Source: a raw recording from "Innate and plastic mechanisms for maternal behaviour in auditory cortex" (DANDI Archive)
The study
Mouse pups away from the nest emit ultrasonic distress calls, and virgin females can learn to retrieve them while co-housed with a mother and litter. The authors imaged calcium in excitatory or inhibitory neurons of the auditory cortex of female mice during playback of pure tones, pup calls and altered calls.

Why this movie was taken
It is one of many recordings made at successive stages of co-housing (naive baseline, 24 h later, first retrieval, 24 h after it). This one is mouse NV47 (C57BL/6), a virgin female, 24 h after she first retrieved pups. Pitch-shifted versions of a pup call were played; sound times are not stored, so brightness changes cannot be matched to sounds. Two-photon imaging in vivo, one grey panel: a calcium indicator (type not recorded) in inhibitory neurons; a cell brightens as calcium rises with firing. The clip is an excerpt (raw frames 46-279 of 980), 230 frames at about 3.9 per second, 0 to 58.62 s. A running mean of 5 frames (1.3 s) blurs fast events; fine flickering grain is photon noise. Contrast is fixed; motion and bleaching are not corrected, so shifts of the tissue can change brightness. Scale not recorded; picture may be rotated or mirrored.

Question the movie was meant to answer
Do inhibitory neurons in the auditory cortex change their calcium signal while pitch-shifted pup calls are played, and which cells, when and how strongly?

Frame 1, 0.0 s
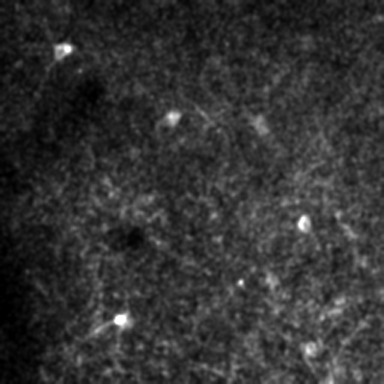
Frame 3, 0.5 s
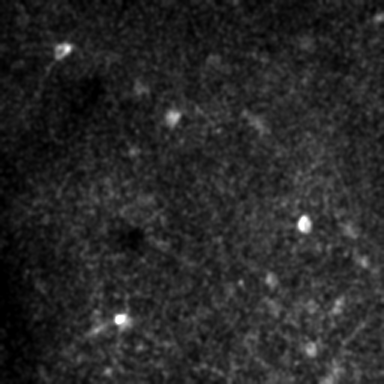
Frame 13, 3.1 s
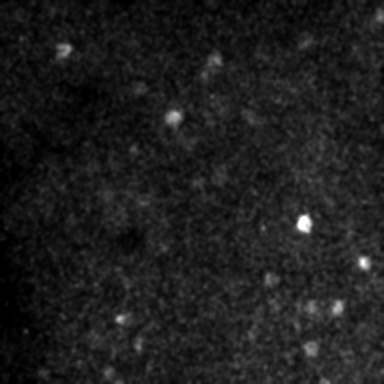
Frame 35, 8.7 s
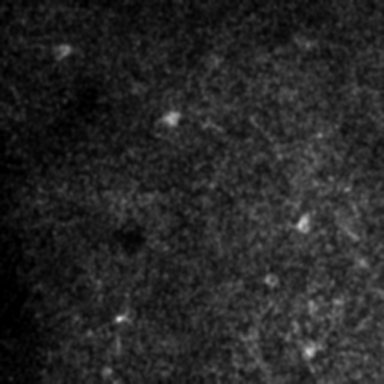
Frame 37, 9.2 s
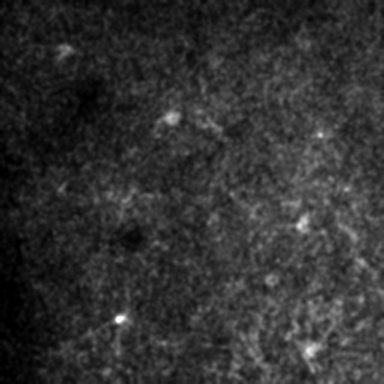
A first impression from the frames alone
A roughly 10.2 s clock drives the neurites and one soma, and the bright first frame fits a further, earlier beat. Seen: field-wide brightening peaks near 9.5, 19.7, 29.9, 39.9 and 50.4 s, and the compact soma rises each time and outlasts the mesh after the strong events. Stepping back one interval from 9.5 s predicts a peak about 0.7 s before the clip. The opening frames look like that tail: bright mesh, bright compact soma with dendrites, mesh dark by about 2 s and soma at half by about 3 s. Inference: the drive is external, most simply call playback, and reaches many interneuron neurites but few somata in this plane. Whether it is hearing or a sound-evoked twitch is open.

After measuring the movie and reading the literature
Brightening follows a hidden 40-frame trial schedule
In this movie the fine fibres of inhibitory neurons in the auditory cortex light up at the same point of a 10.2-second cycle, three other recordings from three mice in all share that cycle and two do not, and the simplest but untested reason is that it is the timing of sound playback.

No sound times, body video, sound-free recording or depth check are available, so the cause of this rhythm is untested. The rhythm itself is plain. All five predicted beats in the movie carry a field-wide brightening, 10.23 s apart. What lights up is a mesh of labelled processes, with one compact cell and its dendrites. The bright opening has the fine structure of later beats, and the timetable puts a peak just before the excerpt; the peak itself is cut off.

I had first measured the compact cell off centre. Re-measured, it rises at five of five beats and fades more slowly than the mesh at each, losing half its opening level by about 2.6 s. The first reader was close. The cell is clipped at the strong beats, which exaggerates its persistence; the one unclipped beat still shows it, 1.79 s against 1.02 s. Of 23 cell bodies, three brighten with the clock and five appear to dim at p < 0.01, though dimming may reflect subtraction of the bright surround. Few bodies join in this plane, as suspected. Two brightenings in this movie fall off the clock.

Counted from the start of each raw file, three of five other movies share the schedule, and in all four locked movies 22 of 23 beats are hit, with seven extra peaks. They cover three mice and begin at unrelated frames. That is what imaging co-triggered with trials would give, and recording lengths of 20 plus multiples of 40 frames fit it. Against it, two prototypical-call movies do not lock, and the tempo movie is about two frames early. Blockwise locking is also sparse in the tempo and NV41 pitch movies.

I conclude that the clock is probably the trial schedule, and that hearing the call is the likeliest but unproven drive. Movement or arousal could do the same. Sideways shift is small at four of five beats, but larger at the last and in some other movies, and depth is unknown. Stray light is unlikely, because the dark patch and margin barely brighten. Averaging cannot create the period: averaged noise reaches a lag-40 correlation of 0.37, against 0.70 here.

The source paper could not be opened; its abstract already concerns inhibitory responses to calls. The nearest paper I opened shows sound-evoked interneuron calcium responses in the same area. What remains new is only the recovered schedule: useful to anyone reanalysing these files, ordinary as biology.

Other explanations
1) Sound-evoked movement or arousal drives the neurites (about 20%): untested, no body video; known to reach cortex. 2) Focus shift from a sound-evoked twitch (about 8% as main cause): in-plane shift at peak brightness is 0.2-0.4 px at raw 85-204, but 2-3 px near raw 245, up to about 2 px in NV47 tempo after beats, and 1.8 px at one NV41 beat. Axial shift untested; some somata dim as the mesh brightens, which it would also predict. 3) Instrument light per trial (about 3%): dark patch and margin barely rise, filaments are resolved. 4) Internal slow rhythm (<2%): would not hold a phase to file start across three mice. 5) Noise or averaging (<1%): jitter test and averaged-noise control.

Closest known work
Nearest paper opened: PMC5876454, sound-evoked GCaMP responses of PV, SOM and VIP interneurons in awake mouse A1, transcranially and in two-photon somata, noting that the population signal mixes somata and dendrites. Same kind of response; it used tones, not pup calls or maternal experience. Left as new: only the recovered 40-frame schedule of these files, a data-handling fact. Others: PMC7677212 (source, not openable, abstract only via record). PMC9905016 (opened): sound-evoked activity in visual cortex explained by small movements; supports rival 1. PMC13326863 (opened in passages): whisking, spontaneous and sound-evoked, in auditory cortex excitatory cells. PMC6338468 (opened in passages): interneuron neuropil as a mean network readout, in striatum. PMC8387235 (opened): same laboratory, photometry. PMC13431271 (opened): auditory cortex in behaving mothers; only its reference list was shown for my words.

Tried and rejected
Processing as cause: a 5-frame mean spans 5 frames, not 40; averaged white noise gives lag-40 correlation up to 0.37 (99.8th percentile of 500 runs) against 0.70 observed. It does widen peaks and blur onsets to about 1 s. The excerpt cuts off the predicted earlier peak, so that peak cannot be seen. Display clipping affects the soma decays. Period other than 40: none better in the main movie from 20 to 80; 80 frames nearly equal (0.69 against 0.72), as expected for a multiple. My first soma survey (86 blobs) and first soma, vessel and hand-placed cell measurements were misplaced or unreliable and are replaced by a check. Not possible: folding all 980 raw frames, triggers, body video, z check, no-playback control.

